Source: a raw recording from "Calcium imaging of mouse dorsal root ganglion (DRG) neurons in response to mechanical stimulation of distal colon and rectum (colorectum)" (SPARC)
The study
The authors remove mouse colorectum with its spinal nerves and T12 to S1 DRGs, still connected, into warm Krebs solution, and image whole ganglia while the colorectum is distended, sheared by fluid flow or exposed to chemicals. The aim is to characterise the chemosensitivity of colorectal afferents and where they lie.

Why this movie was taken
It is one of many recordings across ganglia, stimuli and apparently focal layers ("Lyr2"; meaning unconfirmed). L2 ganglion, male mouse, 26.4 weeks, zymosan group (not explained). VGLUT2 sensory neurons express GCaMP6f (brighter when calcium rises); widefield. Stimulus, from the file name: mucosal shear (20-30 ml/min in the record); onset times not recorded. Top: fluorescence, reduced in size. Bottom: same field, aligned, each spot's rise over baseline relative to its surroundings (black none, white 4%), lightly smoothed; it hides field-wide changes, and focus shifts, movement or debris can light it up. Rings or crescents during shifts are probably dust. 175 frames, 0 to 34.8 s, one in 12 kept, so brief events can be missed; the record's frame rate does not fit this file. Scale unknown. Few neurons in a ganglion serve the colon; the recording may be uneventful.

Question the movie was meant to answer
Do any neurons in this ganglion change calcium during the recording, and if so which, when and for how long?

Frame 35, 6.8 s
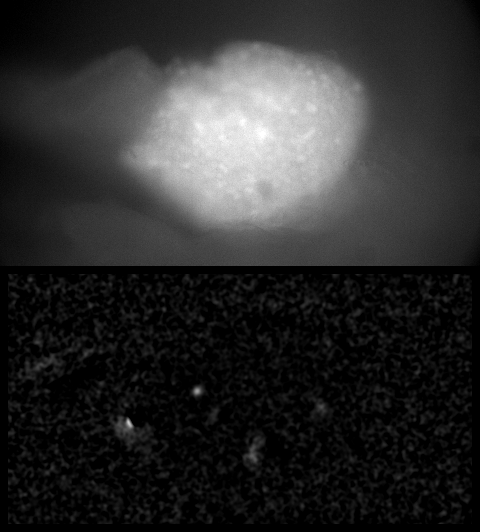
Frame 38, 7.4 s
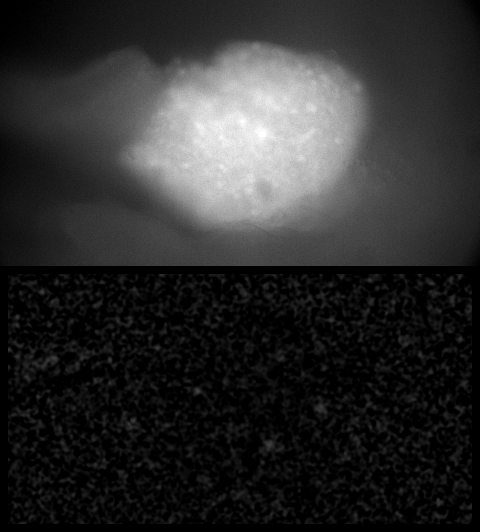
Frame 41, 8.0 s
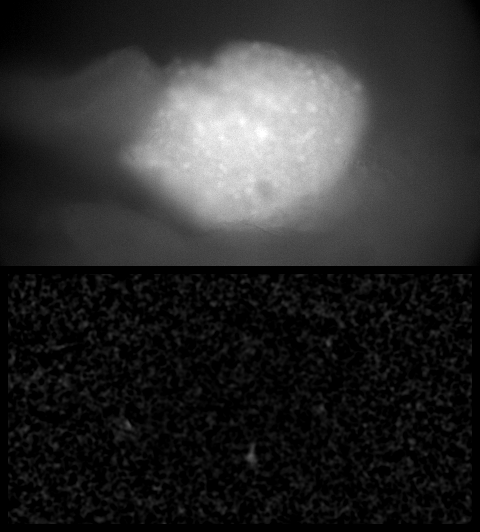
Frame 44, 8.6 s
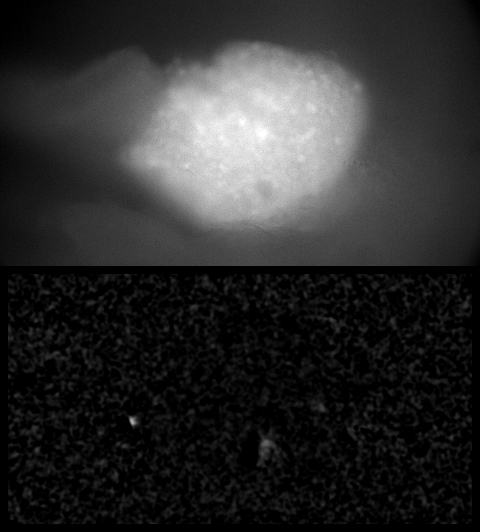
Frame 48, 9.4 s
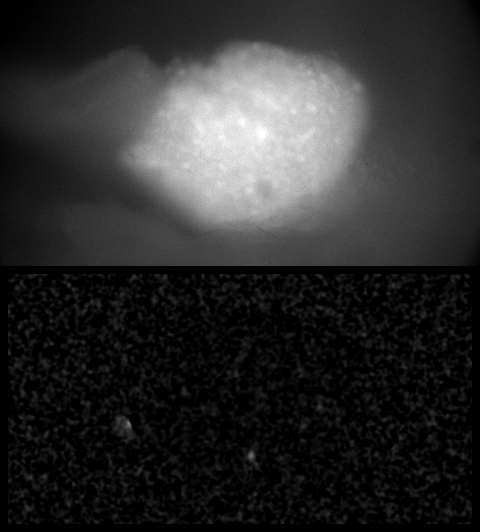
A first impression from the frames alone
The two moving marks may be fixed dust that reports movement of the whole ganglion, hidden by alignment. Two distant sites change together and apparently in the same direction: at 8.6 to 8.8 s and around 18.8 to 21.8 s, each has a dark area on its nerve side and a bright patch on the other, while at other times brightness moves to the opposite side. The notes read this as loose material over still tissue. But the field is aligned: if the tissue moves and dust stays fixed in the optical path, alignment makes the tissue look still and the dust move, with one shared displacement. That explains the synchrony better than two separate bits of debris, and would make these marks a record of tissue motion from flow, gut contraction or table drift.

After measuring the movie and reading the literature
Loose material sways over a still ganglion
Two flickering marks on this sensory ganglion do move together, but they are not fixed dust revealing hidden tissue motion: the tissue hardly moves, and something lying over it, at least at one mark, shifts sideways by several pixels for a reason the recording does not show.

Not testable here: what the moving material is and what drives it. There are no stimulus times, depth data or second colour.

What is seen: two distant marks on this L2 ganglion change together. Each is a reversing left-right dipole, with or without alignment. They correlate at r 0.70, and at 0.60 for frame-to-frame changes, above every time-shifted control (0.37, 0.29). About half the variance is not shared.

The reader proposed dust fixed in the optics over a moving ganglion, hidden by alignment. Its predictions fail. The camera pattern sits at zero shift in 175 of 175 single frames; the same test finds 24 unlocked frames in the L2 distension movie, though it would miss shifts below about a quarter pixel. Tissue wanders by only 0.5 px. In 3 of 3 L2 movies a dark rod at the tip moves 3.0-4.6 px in camera coordinates between its extremes. Because choosing extremes is partly circular, I also sorted frames by the other mark: the rod then moves 2.7 and 2.9 px in the two shear movies (0 of 500 random sorts as extreme), but 0.14 px in the distension movie (p 0.41). Sorting by tissue x shift moves it by 0.1-0.4 px. Tissue shift and trend explain 15% and 11% of the two signals. Synthetic fixed spots and rods placed away from flashing cells give at most 2.3%, against 4.5-5.8% seen. The marks are not seen at these camera positions in 3 of 3 other ganglia.

Against my reading: synchrony fails two of three tests in the distension movie; my first rod measure had a wide null, and my first synthetic rods exceeded the observed size because a flashing spot lay in the box. Both were replaced, as listed. Signals in the same boxes in L5 and L6 are as large (3.0-5.8%), in files with detected shifts, so size alone does not prove loose material. The rod's own displacement carries the claim. For the dark spot the evidence is weaker: its core follows the tissue within 0.5 px, and only a flanking shadow moves.

Could processing have made it? Not the alignment or the display: the signals are in the unaligned top panel. Keeping one frame in 12 aliases the timing, so rates and exact onset cannot be read; averaging 20 frames blurs the rod's size of shift. Size reduction cannot create a 3 px shift.

Best account: loose or tethered material over still tissue (about 80%). A shared disturbance is supported in the two shear movies; flow or vibration is a guess. PMC7991386 reports whole-DRG motion of more than 30 um, a different thing. Nothing biological is new; these sites should be masked before looking for calcium responses.

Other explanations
1. Fixed dust plus hidden tissue motion (the reader's reading): for, synchrony and shared direction; against, 175 of 175 frames at zero camera shift, rod moves 3.0-4.6 px in 3 of 3 L2 movies, absent in 3 of 3 other ganglia. <2%. 2. Flexing of the ganglion's own surface membrane, not separable from a tethered strand with these data; counted inside the 80%. 3. Focus or tilt changes acting on out-of-focus objects: about 8%; a 3-4 px sideways rod shift without tissue shift is hard to get this way, but focus was not measured. 4. Refraction from a moving fluid surface: about 4%; the objective is water-dipping and neighbouring tissue jitters <0.1 px. 5. Two unrelated moving objects: <3% for the two shear movies; more open in L2 distension, where two of three synchrony tests fail. 6. Neuronal calcium: <1%; reversing dipoles and a displaced rod.

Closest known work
PMC7991386 (opened, passages) is nearest: same preparation, whole-DRG motion reported and corrected. What differs: here the tissue is nearly still and local overlying material moves. PMC6513768 (opened, passages): similar preparation; DRG translation must stay within a few microns. PMC9518861 (opened, passages): motion-induced fluorescence artefacts in general. PMC7318612 (not opened, search result only): axial motion artefacts. What is left as new is only the description of this artefact in these files; moving debris in imaging is everyday knowledge.

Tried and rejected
First rod-centroid measure (about 4 px): its random 20-versus-20 null reached 4.73 px (95% 1.51) in the main movie and gave undefined values in places, so I replaced it by a threshold-free row minimum. First synthetic rods gave 6.8-7.2%, larger than the observed signal, but the test box contained a flashing cell-like spot at about (124,197); moved away, zero-contrast boxes give 0.7-0.8% and rods at most 2.1%. Dust controls: a disc choice landed on the frame corner; a second choice was not clearly dust. Ring sites from L5 and L6: two uncontaminated ones change 0.8-0.9% in the main movie, against 2.9-8.9% in L5 and L6; two others are contaminated by the flashing spot and one is weak everywhere. Ring brightness against registration was inconsistent (L5 r -0.72, L6 r -0.21). PC1 at the same boxes is 3.0-5.8% in L5 and L6, as large as here, in files where tissue moves or registration is seen. Dark-spot and tip shifts correlate with tissue in y (0.92 and 0.67); this is mostly the shared slow drift. The bright top row is an acquisition feature shared across the L2 and T13 movies. Lyr1 and Lyr2 were not recorded together (dark PC1 r 0.27; tissue y r -0.62). Two sustained cell-like spots correlate with the marks at r 0.07-0.33.

